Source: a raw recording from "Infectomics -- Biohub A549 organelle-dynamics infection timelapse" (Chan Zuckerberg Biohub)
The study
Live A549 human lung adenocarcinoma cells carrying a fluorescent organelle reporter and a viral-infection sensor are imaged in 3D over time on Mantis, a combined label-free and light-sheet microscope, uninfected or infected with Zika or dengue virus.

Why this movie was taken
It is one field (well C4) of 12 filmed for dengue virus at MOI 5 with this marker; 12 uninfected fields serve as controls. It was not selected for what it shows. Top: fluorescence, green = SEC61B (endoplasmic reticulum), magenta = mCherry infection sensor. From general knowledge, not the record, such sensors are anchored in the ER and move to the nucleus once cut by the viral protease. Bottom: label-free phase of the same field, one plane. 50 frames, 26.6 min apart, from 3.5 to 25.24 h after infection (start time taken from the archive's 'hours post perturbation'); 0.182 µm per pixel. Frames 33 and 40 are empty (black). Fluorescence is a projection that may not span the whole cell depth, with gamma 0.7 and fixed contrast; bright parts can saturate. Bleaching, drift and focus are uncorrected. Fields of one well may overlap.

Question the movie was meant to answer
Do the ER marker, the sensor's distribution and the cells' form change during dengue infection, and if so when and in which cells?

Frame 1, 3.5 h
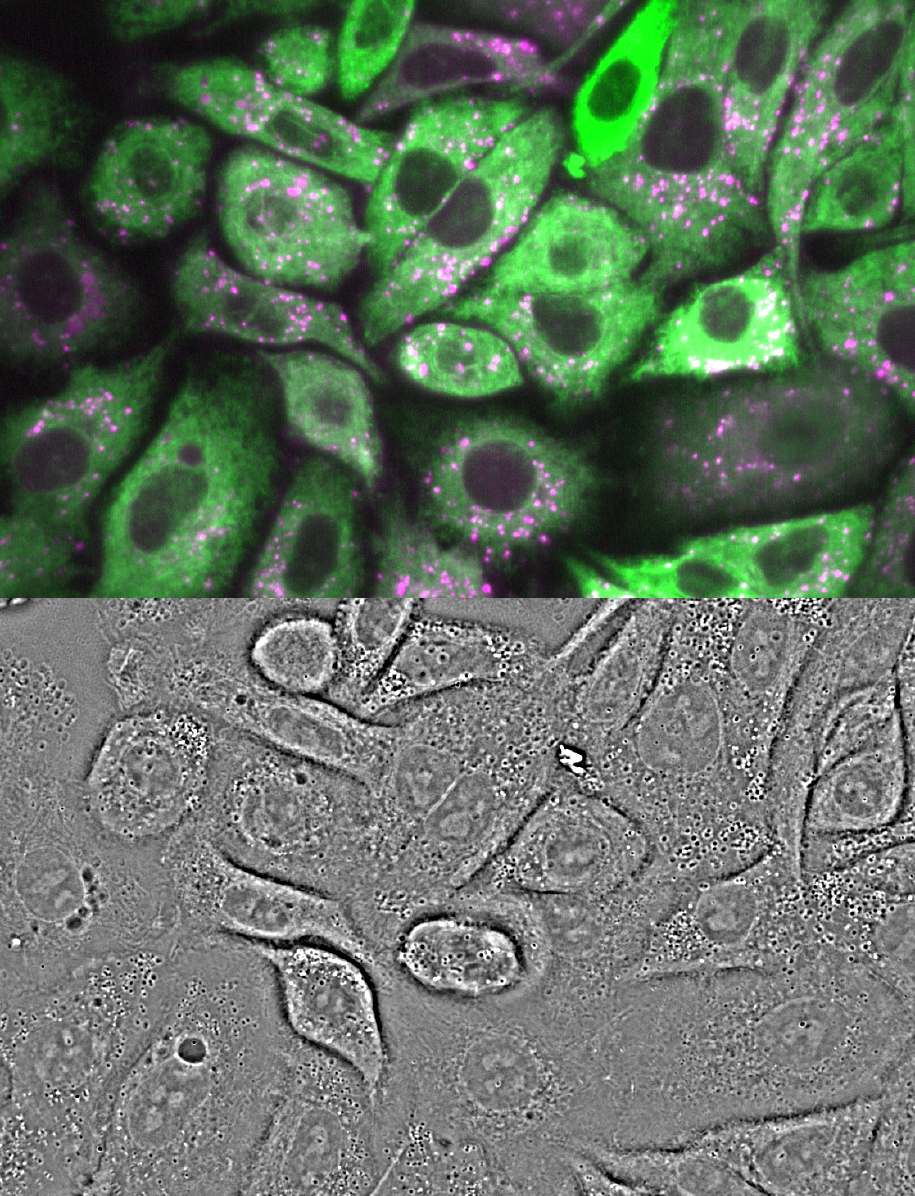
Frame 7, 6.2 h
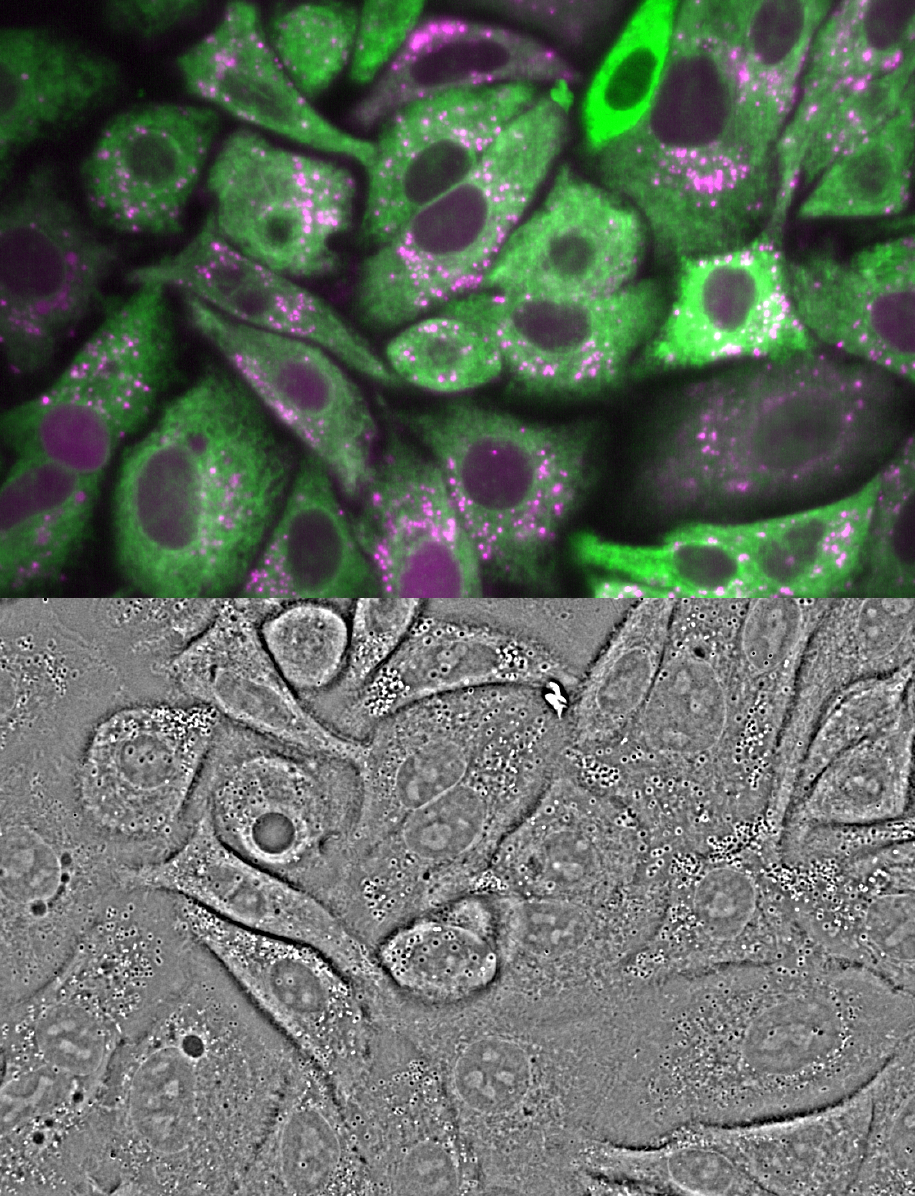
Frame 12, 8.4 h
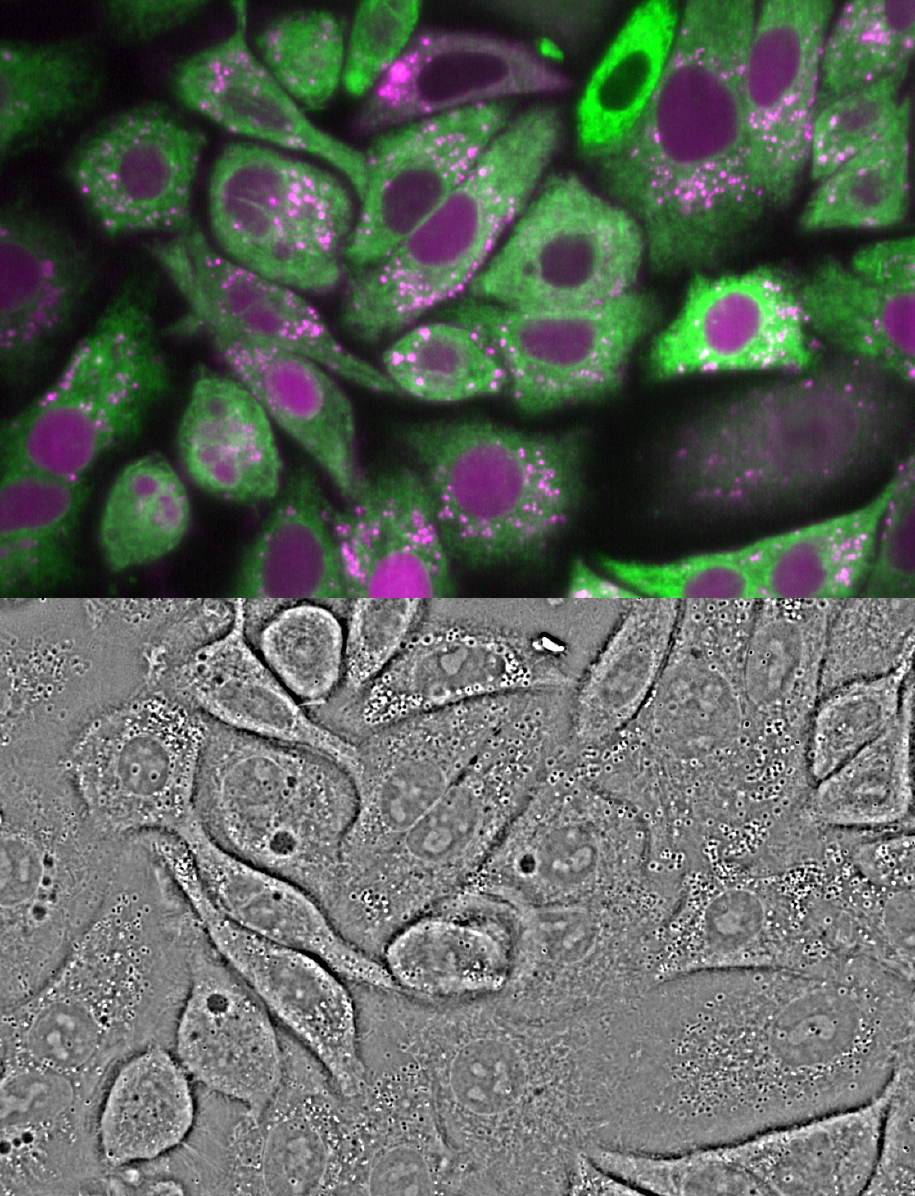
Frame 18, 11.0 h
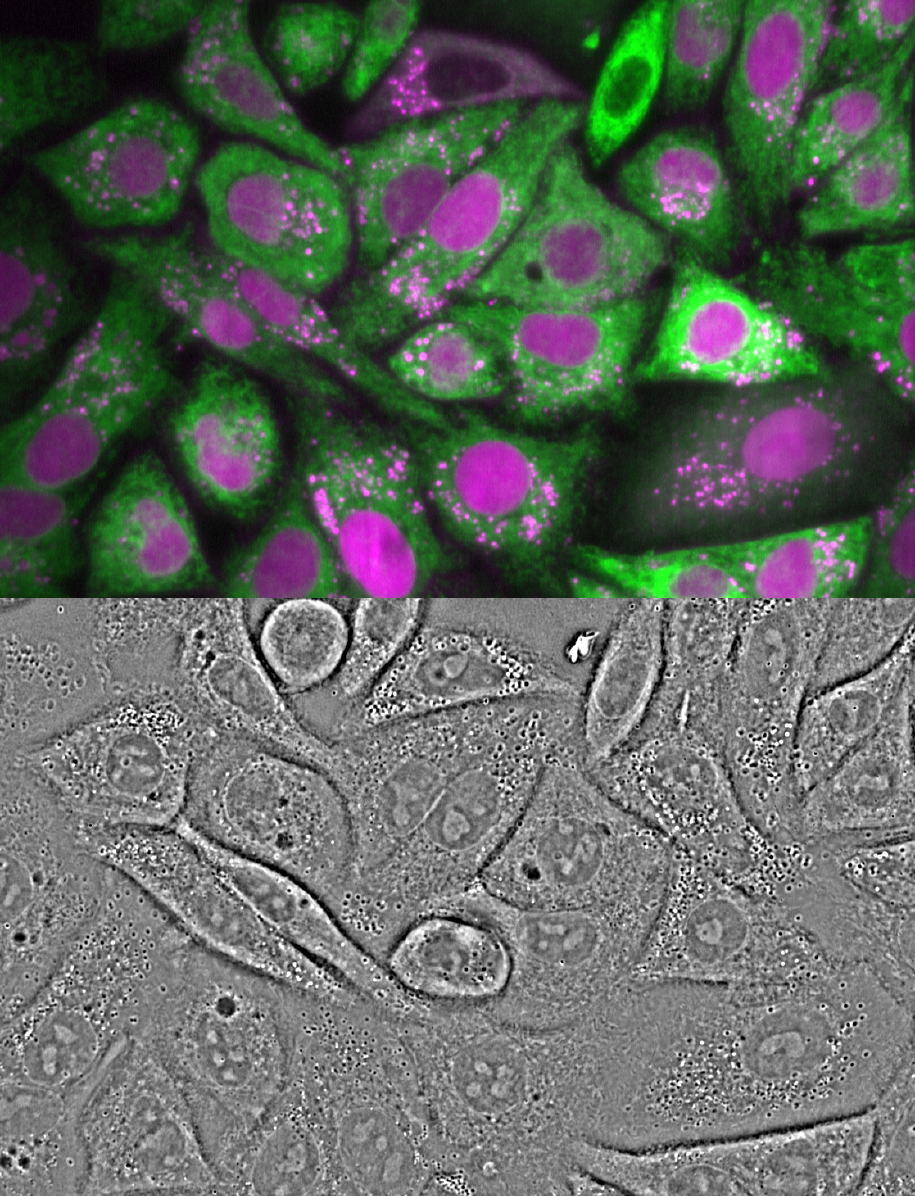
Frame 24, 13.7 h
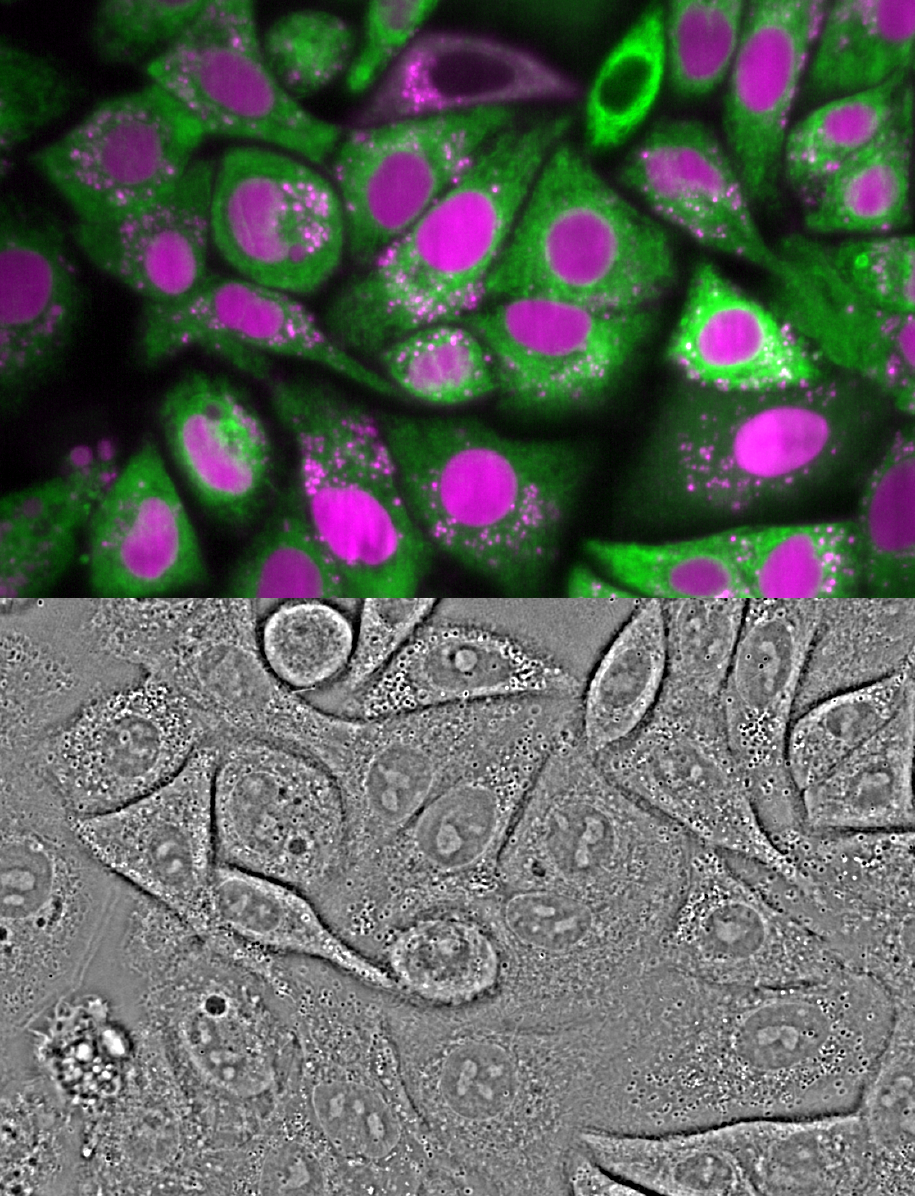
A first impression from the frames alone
A sensor-rich cell excludes mCherry from its nucleus for the whole movie and gathers it in a juxtanuclear patch. Seen: the cell carries abundant diffuse cytoplasmic sensor and little SEC61B. Its nucleus stays dark to 25.2 h while nearly every scorable neighbour fills, and by about 22 h its puncta have become a bright patch on one side of the nucleus. Inference: it may be uninfected, restrict infection after entry, or carry sensor that is poorly cleaved or mislocalised. The late patch resembles a Golgi or pericentriolar store, which would suit sensor that has left the ER. At MOI 5, and with nearly all scorable neighbours responding, a lone cell that survives is a useful candidate for natural resistance.

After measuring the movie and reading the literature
One cell in a dengue-infected field looks uninfected
In three dengue-infected fields about 59 nuclei filled with the infection sensor, while one sensor-carrying cell kept its nucleus dark for 25 hours and resembled cells from uninfected wells; whether the virus missed it, its sensor was broken or it resisted was not tested.

What cannot be tested comes first: there is no viral stain, entry assay or sensor test for this cell, so why its nucleus stays dark is inference.

What is seen is one cell. Its nucleus is darker than its cytoplasm in 46 of 46 usable frames (N/C 0.32-0.54), while five tracked neighbours' nuclei rise from 58-118 to 218-788 units by 16.8 h, so the measurement catches translocation. In three dengue C4 fields 59 bright nuclei were detected at 13.7 h, and by eye one clearly sensor-positive cell stayed dark. Five other dark cells I named hardly carry the sensor; the one beside the spindle dies by 22 h.

The cell resembles uninfected cells. Eight of eight tracked control cells keep nuclei darker than cytoplasm, and one low-SEC61B control cell is a close match in N/C ratio, mCherry and green decline, and later divides. Diffuse red outside nuclei fades across the dengue fields and not in the controls, and the spindle keeps it. Its SEC61B retention at frame 43 lies above 13 of 13 responders and within six controls. Against this, at frame 31 it lies within both groups, its diffuse red grew more than in any of six controls, and sensor-less cells in dengue fields also kept green before they died.

The late patch does not stand as described. Puncta gather on one side by 8.4 h; later the clump becomes confluent and moves below the nucleus, without growing or taking a larger share of the cell's red. Control clumps reach similar sizes, but at frame 46 the patch was more compact than any large control clump listed. Projection could merge dots at different depths into one patch. It could also add out-of-focus light to the nucleus or hide a faint nuclear signal, but not a filling like the neighbours'.

The simplest explanation is no productive infection in time to show. Ideal Poisson statistics at MOI 5 leave 0.7% of cells without virus, so one in about 60 is unremarkable (inference; effective MOI unknown). A broken sensor is the main rival. Resistance has no positive support: similar low-SEC61B or sensor-rich cells filled strongly, and survival is common among responders.

No paper comes with the record. The nearest paper opened, PMC9640912, shows dengue-infected cells translocating from about 8 h and mock cells not. Only this single, unexplained case is added. NS3 or dsRNA staining would separate no infection from a broken sensor; restriction would also need evidence of entry.

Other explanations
1. Infected, but the sensor cannot report (no cleavage site, no NLS, truncated): about 30%. Needs a sensor test and NS3 stain, not available. For: sensor defects exist; I named five nearly sensor-less cells (1 main, 2 in each other C4 field). The main one, beside the spindle, had nuclear mCherry near 0 and died by 22 h. These are missing-sensor cells, not uncleavable-sensor cells. Against: late SEC61B retention like controls (weak). Survival does not decide: bright-nucleus counts fell only from 28 to 20, 16 to 10 and 15 to 13 between frames 24 and 50 (counts, not tracks).
2. Restriction after entry: about 12%. Needs evidence of entry; nothing here separates it from a missed cell. Low SEC61B or strong sensor is not sufficient for protection: a low-SEC61B cell at lower right of the main movie and sensor-rich, low-green cells in other3 filled strongly.
3. A Golgi or pericentriolar store special to late infection: unlikely. Control movies' largest puncta clumps were 17-60 um2 (juxtanuclear examples). Its confluence at frame 46 was not matched. No compartment marker, so Golgi, lysosome or other is open.
4. Projection, bleaching, focus or bleed-through causing the dark nucleus: under 3%. Neighbouring nuclei fill in the same frames.

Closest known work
PMC9640912 is the only paper opened (passages read): FlavER reporter in U2OS cells, dengue at MOI 10. Same: an ER-anchored reporter released by the viral protease enters the nucleus from about 8 h; mock cells show no rise. Differs: cell line and construct; ER signal rises with infection there, whereas SEC61B falls in responders here; no lone non-responding cell in the passages read. What is left as new: only the single-cell case, with cause unknown.
PMC5697845 (abstract only): dengue protease detection in BHK-21 cells with a nuclear-translocating Cre. Same principle, different readout.
PMC3931630 and PMC10085801 (abstracts only): red fusions can be cut from partners and accumulate in lysosomes; a possible reason for the puncta, not tested.
PMC6609633 (abstract only): host factors (EMC) needed for dengue infection; nothing links them to this cell.

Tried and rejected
Patch as a late, infection-linked structure: not supported, since a 44 um2 clump is present at 8.4 h and control clumps reach 60 um2, though compactness at frame 46 exceeded controls. Low SEC61B or strong sensor as sufficient for protection: such cells responded. Phase granules as a readout: dropped, because they also thin out in an uninfected control. Survival as evidence of resistance: weak. SEC61B retention: separates at frame 43 but not at frame 31. Per-cell ring measure of diffuse red: unreliable in responders. Not run: formal tracking of all cells; the other eight or more dengue fields; stains.

